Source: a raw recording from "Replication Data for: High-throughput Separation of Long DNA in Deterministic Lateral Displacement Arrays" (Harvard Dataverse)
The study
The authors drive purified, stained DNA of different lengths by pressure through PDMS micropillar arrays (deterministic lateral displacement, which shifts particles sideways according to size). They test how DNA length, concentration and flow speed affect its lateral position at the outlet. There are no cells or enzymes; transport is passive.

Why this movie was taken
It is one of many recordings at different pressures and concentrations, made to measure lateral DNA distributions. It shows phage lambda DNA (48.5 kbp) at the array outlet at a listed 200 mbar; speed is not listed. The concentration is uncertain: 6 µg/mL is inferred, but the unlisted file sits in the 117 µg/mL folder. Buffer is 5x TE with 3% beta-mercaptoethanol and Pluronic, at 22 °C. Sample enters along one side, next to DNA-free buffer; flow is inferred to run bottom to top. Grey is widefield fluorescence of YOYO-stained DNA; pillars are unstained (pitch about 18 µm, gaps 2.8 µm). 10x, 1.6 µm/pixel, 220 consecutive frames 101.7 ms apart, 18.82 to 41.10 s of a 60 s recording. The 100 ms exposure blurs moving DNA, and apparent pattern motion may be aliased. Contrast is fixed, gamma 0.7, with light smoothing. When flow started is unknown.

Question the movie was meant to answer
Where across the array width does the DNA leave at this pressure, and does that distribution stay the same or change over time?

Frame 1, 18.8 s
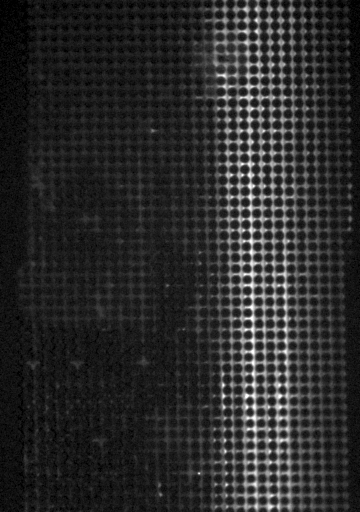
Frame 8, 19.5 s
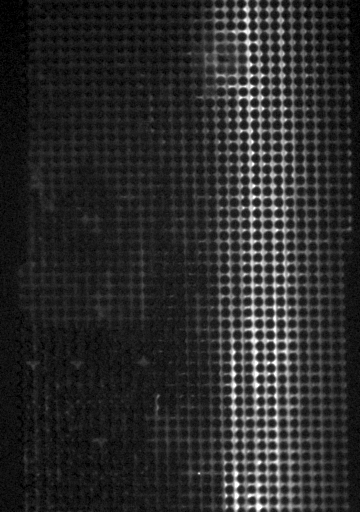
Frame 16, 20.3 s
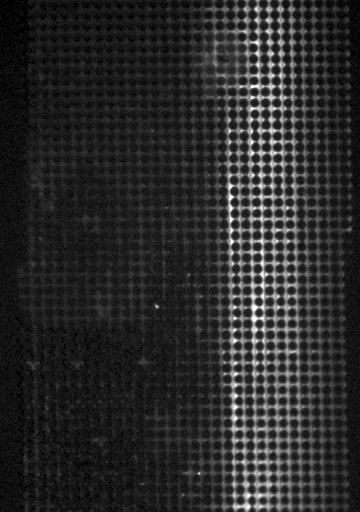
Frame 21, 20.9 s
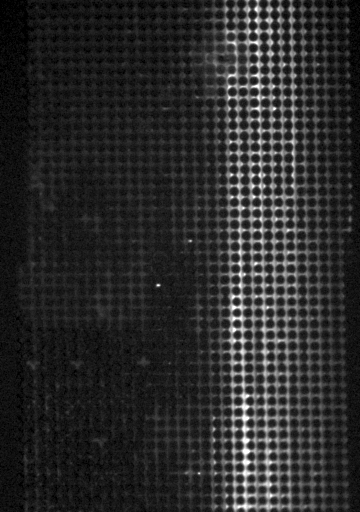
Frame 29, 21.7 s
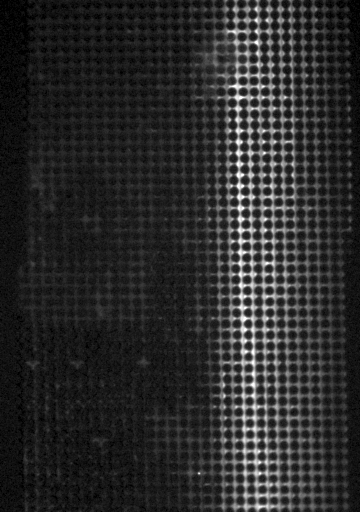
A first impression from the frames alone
DNA is repeatedly redistributed among neighbouring lanes while the band as a whole stays nearly constant. The frames show single-column lanes brightening and fading at different times (three lanes at 19.5 and 23.3 s, even profile at 26.1 s, an outer lane strengthening alone at 35.2-35.7 s, two lanes at 41.1 s), while the band keeps its place. The summary's measurements put single-lane variation at 13-30% against 6-8% for the whole band, with almost no correlation between neighbours. A simple pulse in pressure or total supply would raise all lanes together, so something must move DNA sideways or feed lanes unevenly. Diffusion is far too slow to cross a pitch in this time. Near or above overlap, stretched chains can generate elastic instability, and other work reports flow-rate-dependent concentration waves in lambda DNA (PMC10893274). Seeing this at a concentration that may be 6 or 117 µg/mL would bear on how dilute such behaviour can begin. The cause remains inference.

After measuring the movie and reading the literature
DNA streaks ride single lanes, then switch lanes
In one recording of a micropillar DNA sorter, the DNA band consists of long streaks that arrive from upstream about one lane wide and partly pass, in one direction, into the next lane; the band looks steady mainly because its lanes vary independently and average out.

What counts against this comes first. The one-way lane switching described below is seen in one movie only. In the one other movie able to show it clearly (50 mbar, 117 ug/mL), it is absent: the right neighbour wins in 9 of 15 lanes. Nothing in the archive excerpt opened tests what makes the streaks, because neither the inlet nor a bead control was available.

The DNA band leaving this sorter is not a smooth stream. Followed along the leaning pillar columns, core and inner-edge lanes vary by 13-30% while the whole band varies by 4-6%, well above noise. In 9 of 15 lanes the variation exceeds 10% even averaged over 360 um. That part of the observation holds.

Its wording, DNA redistributed while the band stays constant, suggests that one lane gains what another loses. That is not seen: lanes shifted randomly in time give a band about as steady as the real one (p 0.11-0.36). Some neighbours do correlate at 0.4-0.6, so independence is approximate.

The lanes carry bright and dark streaks, hundreds of micrometres long, entering from upstream at roughly 440-1100 um/s. In most left and core lanes they weaken across the view. They were therefore made earlier.

Part of each streak reappears later in the right-hand lane: above surrogate in 9 of 10 lanes, against 1 of 10 for the left, in both halves of the excerpt, and after removing the receiving lane's own upstream signal. The share passed on grows from 0.24 to 0.63 over 6-36 rows. Columns leaning 1 in 50 should do this to DNA that follows the fluid and is not bumped. This is inference: growth is slower than ideal, two lanes keep most signal in place at 36 rows, and the half-speed of the left lanes is unexplained. Smoothing, blur or averaging could mix neighbours, but not with delay and one-sidedness.

Strong lanes (over 10%) number 2 of 21 at 50 mbar, 6 of 24 at 2000 mbar, and none at 10 or 20 mbar. A flow-driven cause is plausible, but so are shedding of stuck DNA, a patchy feed, or diffusion smoothing slow flows; pressure, concentration and session differ together.

The nearest known result is the source paper's pulsing, undulating T4 stream above overlap; the same group's later waves are at 400 ug/mL. What remains new is single-lane streaks in lambda with one-way handover in one recording whose concentration is unverified. I judge it a new case of a known kind.

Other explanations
1. Local elastic instability shuffling DNA between lanes in the field, 0.10. For: lanes differ. Against: streaks enter already formed and mostly weaken, transfer is one-way in 9 of 10 lanes, no significant compensation. An asymmetric lateral drift produced by elasticity is not separable from geometry here.
2. Release of stuck or clumped DNA on upstream pillars, 0.35 as upstream cause. For: one-lane width, positive skew in 9 of 9 lanes, 0.14-1.46, fixed debris in view. Against: dark streaks are also common.
3. Patchy or pulsing inlet feed, 0.20 as upstream cause. A common pulse is disfavoured because band SD is at or below the independent-lane level; a patchy feed is open.
4. Noise, drift, bleaching, aliasing, under 0.03: autocorrelation 0.93-0.95 and non-periodic streaks tracked across frames. Optical blur into neighbours would be symmetric and undelayed; it can explain the 6-row offset, not the delayed one-sided rise.
5. Diffusive smoothing during slow transit, instead of an onset speed, could explain the quiet 10-20 mbar movies: not excluded.

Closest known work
Nearest: PMC9611613 (source, opened in part): same device and kind of sample; concentration pulses and undulation of T4 at C/C* 8.8 and mm/s speed. Left as new: single-lane, mostly independent streaks in lambda, and delayed one-way handover (1 movie).
PMC10893274 (opened in part): lambda at 400 ug/mL; coherent waves with lateral coupling in dense ordered arrays, coupling only along the flow in a sparse array. Differs: much higher concentration, no 1-in-50 lean; here a dense array shows little lateral coupling.
PMC10603618 (passages opened): waves at 400 ug/mL, onset estimates at De of tens to hundreds depending on orientation. Differs as above.
PMC5827740 (passages opened): zigzag and displacement modes, and elasticity changing the critical size. Same geometric principle, with beads; no streak correlation.
PMC5430809 (abstract only): elastic turbulence in entangled DNA in a rheometer.

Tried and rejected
Vertical (untilted) columns: rejected, columns lean 1 in 49. Lane compensation: tested with circular-shift surrogates, not found. Zero-lag neighbour correlation as a test of transfer: misleading, small while the lagged one is strong. Speeds at 2000 mbar: below frame resolution, not used. The 20 mbar surrogate test failed; it was rerun with 20, 10 and 50 mbar in a check and gave no handover. In main, two lanes (x=218, 296) have a same-lane signal larger than the right-neighbour signal even at 36 rows, and x=262, 296 keep left-neighbour correlations of 0.38-0.46. Wall slopes were too noisy to fix the flow axis. Processing: the movie shown is an excerpt (22 of 60 s), 0.5 px smoothed, gamma 0.7 (inverted before measuring), 100 ms exposures. Smoothing and averaging over 44-100 rows can blur neighbours and lower CV, but cannot create delayed one-sided transfer; both halves of the excerpt agree. Slow trends over the full recording are not covered.

